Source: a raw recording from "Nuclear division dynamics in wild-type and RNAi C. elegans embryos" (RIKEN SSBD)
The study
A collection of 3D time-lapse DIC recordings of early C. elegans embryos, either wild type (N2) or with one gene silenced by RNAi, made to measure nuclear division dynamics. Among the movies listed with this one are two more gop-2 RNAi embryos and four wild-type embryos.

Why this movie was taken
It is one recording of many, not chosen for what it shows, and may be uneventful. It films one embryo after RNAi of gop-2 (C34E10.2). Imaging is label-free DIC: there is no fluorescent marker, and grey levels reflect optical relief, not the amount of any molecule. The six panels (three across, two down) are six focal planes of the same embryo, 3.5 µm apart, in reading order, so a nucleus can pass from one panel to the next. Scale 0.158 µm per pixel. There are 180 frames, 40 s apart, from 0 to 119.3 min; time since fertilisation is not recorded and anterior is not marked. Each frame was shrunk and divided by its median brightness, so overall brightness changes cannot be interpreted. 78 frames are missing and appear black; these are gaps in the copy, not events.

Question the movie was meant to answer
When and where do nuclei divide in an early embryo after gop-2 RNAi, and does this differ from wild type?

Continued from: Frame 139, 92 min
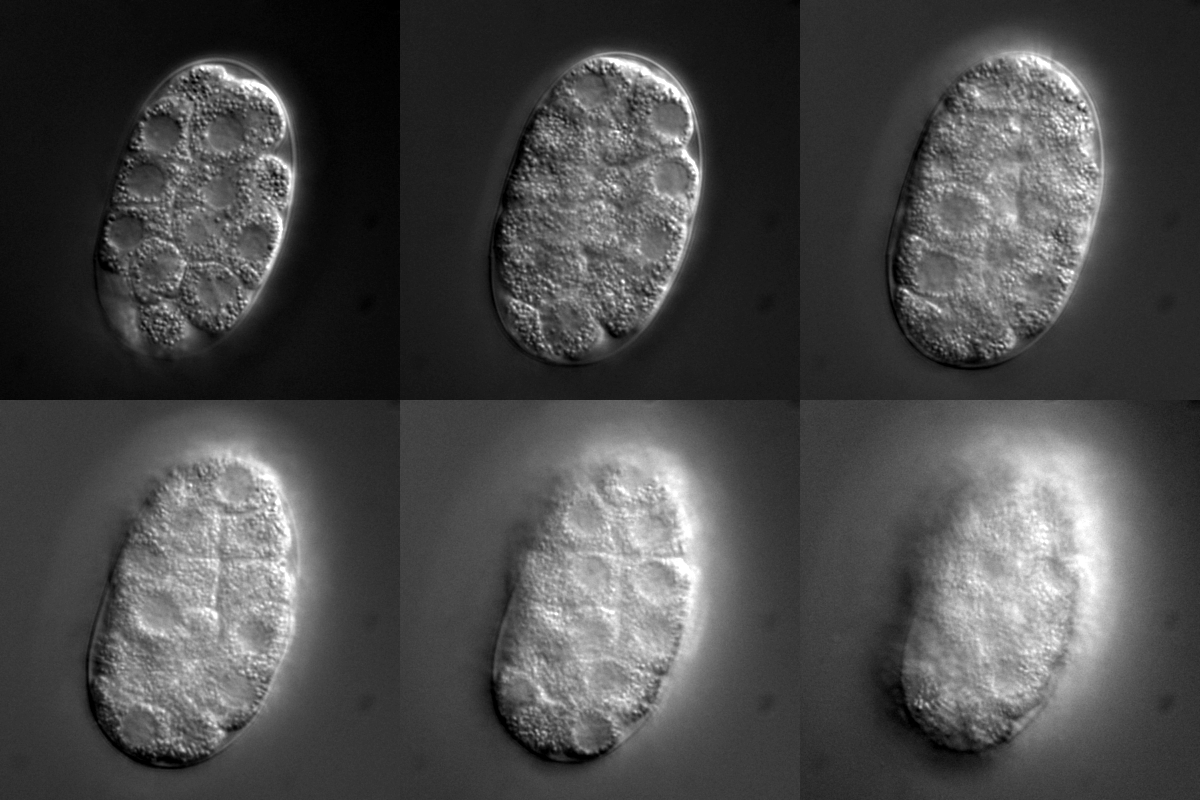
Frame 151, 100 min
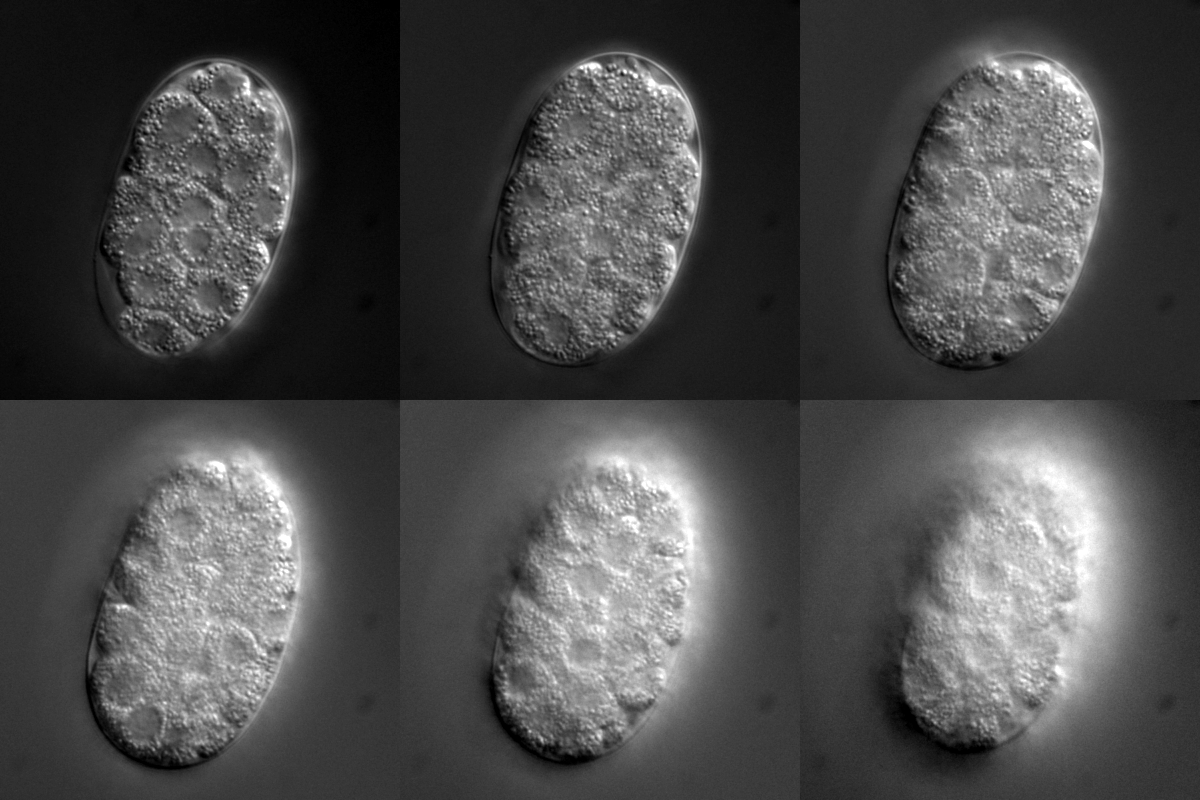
The AB cells have gone through another near-synchronous division round, about 25 minutes after the last, and the two E daughters are dividing with them. Most AB nuclei were large and intact through 95 min; by 96 min some mid-body ones were blurred and elongated, probably at envelope breakdown. By 99-100 min clefts notch both flanks and the anterior end, and smaller clearings sit in smaller cells, probably re-forming daughter nuclei. Thirty-two AB cells would be complete, but I cannot count them all. The interval, up from 17 minutes, supports a lengthening cycle. The straight deep midline persists to 96 min and then breaks up as cells divide and rearrange.

The two large interior nuclei, presumably Ea and Ep, held their places until Ea's dissolved at 97–99 min and Ep's at about 100 min, when a small new nucleus appeared near Ea's former place. Breakdown to breakdown, their cycle took about 37–39 minutes against about 21 for MS. In wild type E daughters also take far longer than MS daughters, about 40–42 against 22–24 minutes (PMC4152275), because they gain a gap phase and ingress before dividing.

Posteriorly, crisp small nuclei at 93–95 min confirm that Ca and Cp divided, and the cleft there closed. No gop-2 defect is evident.

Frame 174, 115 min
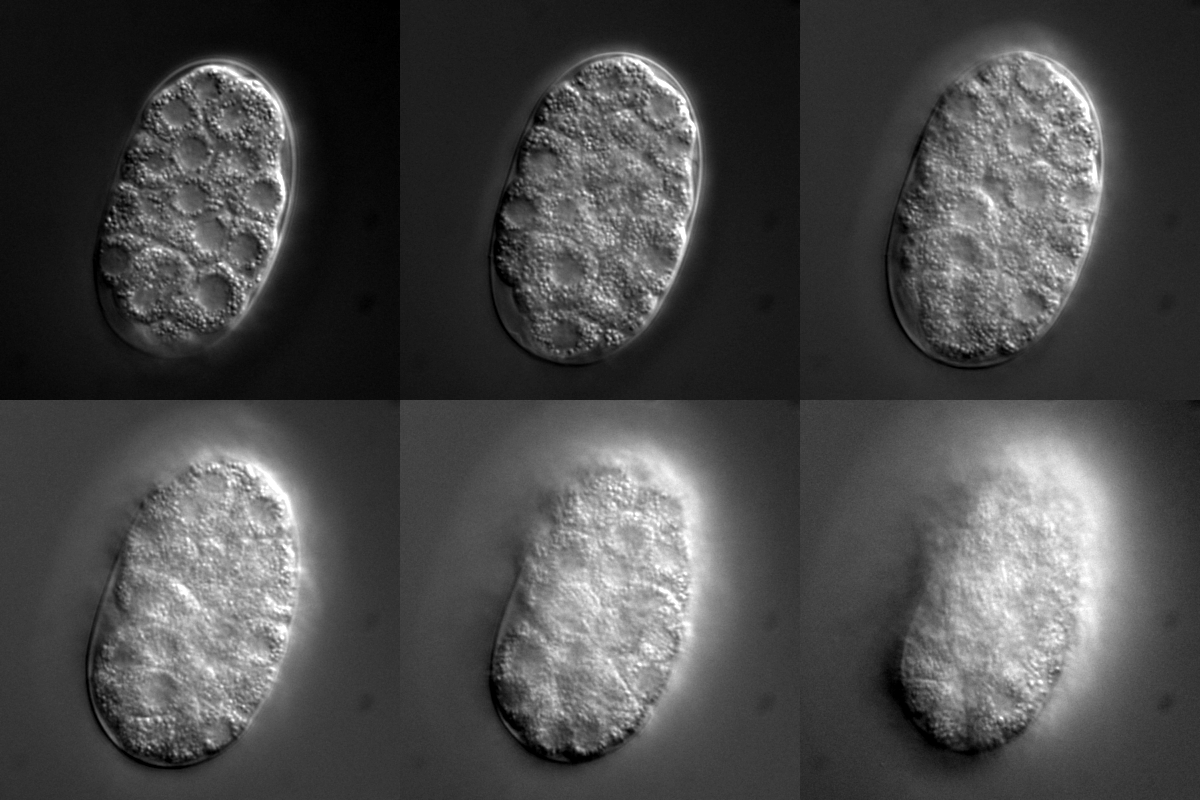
The AB cells have finished the division seen at 100 min and entered another long interphase, while the deeper P1 descendants keep changing. Small AB nuclei were widespread by 103 min, then grew and sharpened as import expanded them. By 115 min many superficial nuclei are round and intact, about 19 minutes after the last envelope breakdown began. A complete count of 32 is not possible.

The E daughters' division has finished: two small nuclei formed at 101–102 min on either side of the former Ep nucleus, and others had formed around Ea's place, so four E cells are probably present. Large cells with rounded boundaries now fill this interior region.

The presumed D nucleus, sharp until 105 min, dissolved at 106–107 min, about 34 minutes after P3's, probably at mitosis. A gap opened between the adjoining flank and the shell at 105–107 min, so mitotic rounding or ingression nearby may have pulled the surface inward. Along the deep midline, a row of nuclei clear at 103-105 min was largely lost by 108 min, probably MS descendants entering mitosis about 25 minutes after their last round, although this shift could also have moved nuclei out of focus.

A posterior cell that looks rounded in the shallowest plane has an intact nucleus one plane deeper, so it is in interphase; its lineage is uncertain. No gop-2 defect is evident.

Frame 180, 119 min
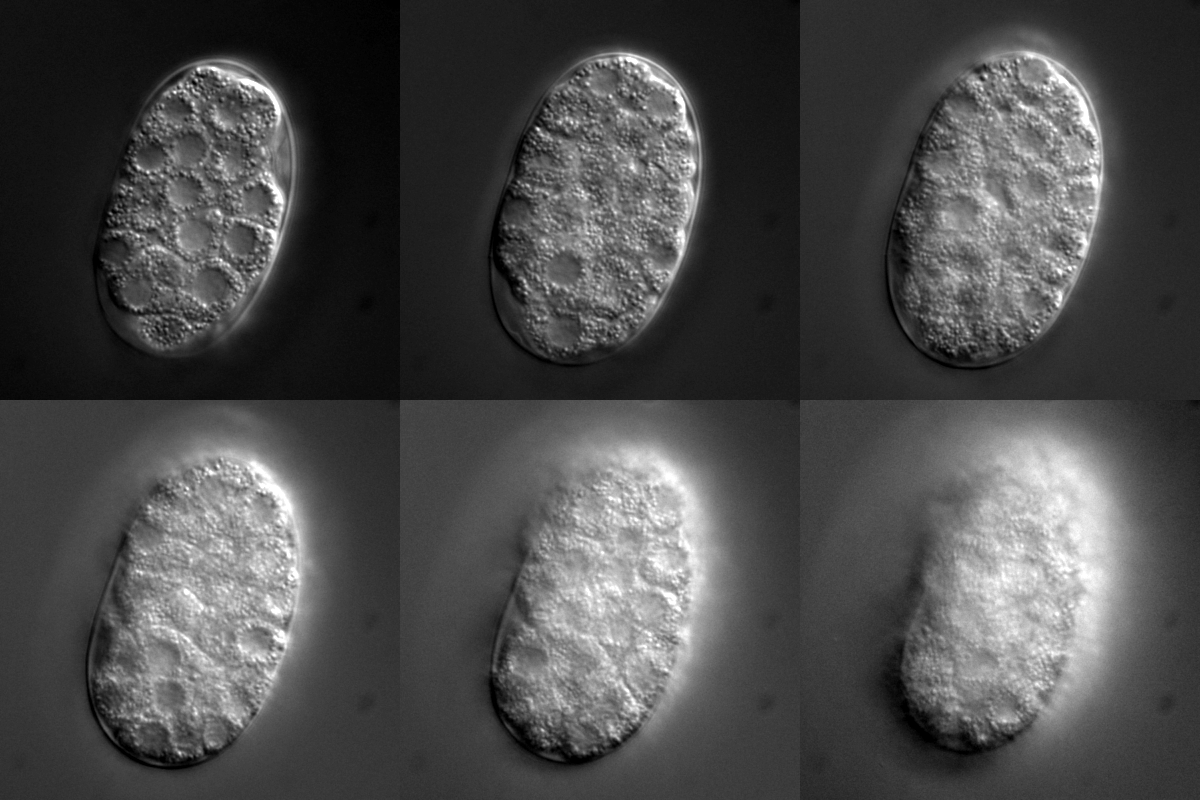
Most AB cells are still in interphase as the recording ends, with large, sharp nuclei about 23 minutes after the last round's envelope breakdown began. That approaches the previous 25-minute interval without reaching a new division.

The posterior cell that looked rounded keeps its crisp, full-sized nucleus in the second plane and shows no furrow.

The cells are mainly rearranging. The gap between the posterior flank and the shell persists without clearly widening, so that surface is held inward rather than still withdrawing. Nuclei have entered the shallowest plane on both sides, and a small gap has opened at the shell on the other flank in that plane. A simple roll should raise one side and lower the other, so local contraction or crowding probably contributes. Large interior nuclei remain in the third and fourth planes, probably in the four E cells, which should be early in another long cycle; none has visibly divided here.

Overall, division order and lengthening AB cycles look normal by eye. A subtle gop-2 effect would need measured comparison with wild type.

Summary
This embryo turned one polarised zygote into lineages with different division clocks. Actomyosin ruffling gathered into a pseudocleavage furrow (0–5 min), which relaxed as a posteriorly displaced spindle formed (13 min). The first furrow was cutting in by 14 min, and an unequal cleavage gave AB and P1 by 19 min; both divided between 23 and 31 min. AB's daughters divided between 38 and 41 min, EMS at 43–44 min and P2 by 47 min, giving eight cells. The embryo then rolled toward a dorsal view (47–52 min).

AB nuclei broke down nearly together at about 54, 70 and 96 min and had not done so again by 119 min. These intervals, about 17, then 25, then more than 23 minutes, show the early cycles lengthening. MS, E and C followed the AB cells in order (59–67 min), then P3 (71–75 min), the probable MS daughters (80–85 min), the C daughters (89–93 min) and the presumed E daughters (97–102 min). One E daughter had shifted plane by 92 min, consistent with ingression at gastrulation. In wild type, PAR polarity and Wnt and Notch contacts organise this pattern, but none was imaged here.

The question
Partly answered. The movie shows when and roughly where nuclei divide. The best-timed rounds are AB's daughters (38–41 min), EMS and P2 (43–47 min), the next AB round (53–58 min), MS, E and C (59–67 min), P3 (71–75 min), the later AB rounds (70 and 96 min) and Ea and Ep (97–102 min). The AB and P1 divisions share one unseen eight-minute window, so the AB–P1 delay is unmeasured. Division order, asymmetry and cycle lengthening look normal by eye, with no clear gop-2 phenotype. A difference from wild type cannot be excluded without measured comparison, proof of knockdown and temperature. Rolling, incomplete counts and uncertain late MS, C and D descendants limit later stages.

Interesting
1. The presumed E daughters kept intact nuclei while the MS daughters and two AB rounds came and went, then divided at 97–102 min. Their cycle, about 37–39 minutes between envelope breakdowns against about 21 for MS, resembles wild type (about 40–42 for E daughters and 22–24 for MS daughters; PMC4152275), so the endodermal delay that accompanies ingression seems intact after gop-2 RNAi. Identity rests on position and descent. Tracing histone-labelled nuclei with an endoderm reporter in control and gop-2 RNAi embryos would test this.

2. The embryo rolled about its axis soon after P2 divided. Opposite shifts of the superficial AB nucleus (about 8 µm) and the deep MS nucleus (about 6 µm) make the roll fairly certain. Cortical flows or relaxation under compression could drive it. Comparing uncompressed embryos, with beads on the eggshell and labelled myosin, would separate these causes and show whether the shell turned.

3. The posterior flank drew away from the shell at 105–107 min and stayed away to the end. The presumed D nucleus beside it dissolved at the same time, so mitotic rounding could have pulled the surface in, but apical constriction during ingression, crowding or another partial roll remain possible. Imaging membranes and myosin, then inhibiting myosin acutely, would test whether contraction is needed.

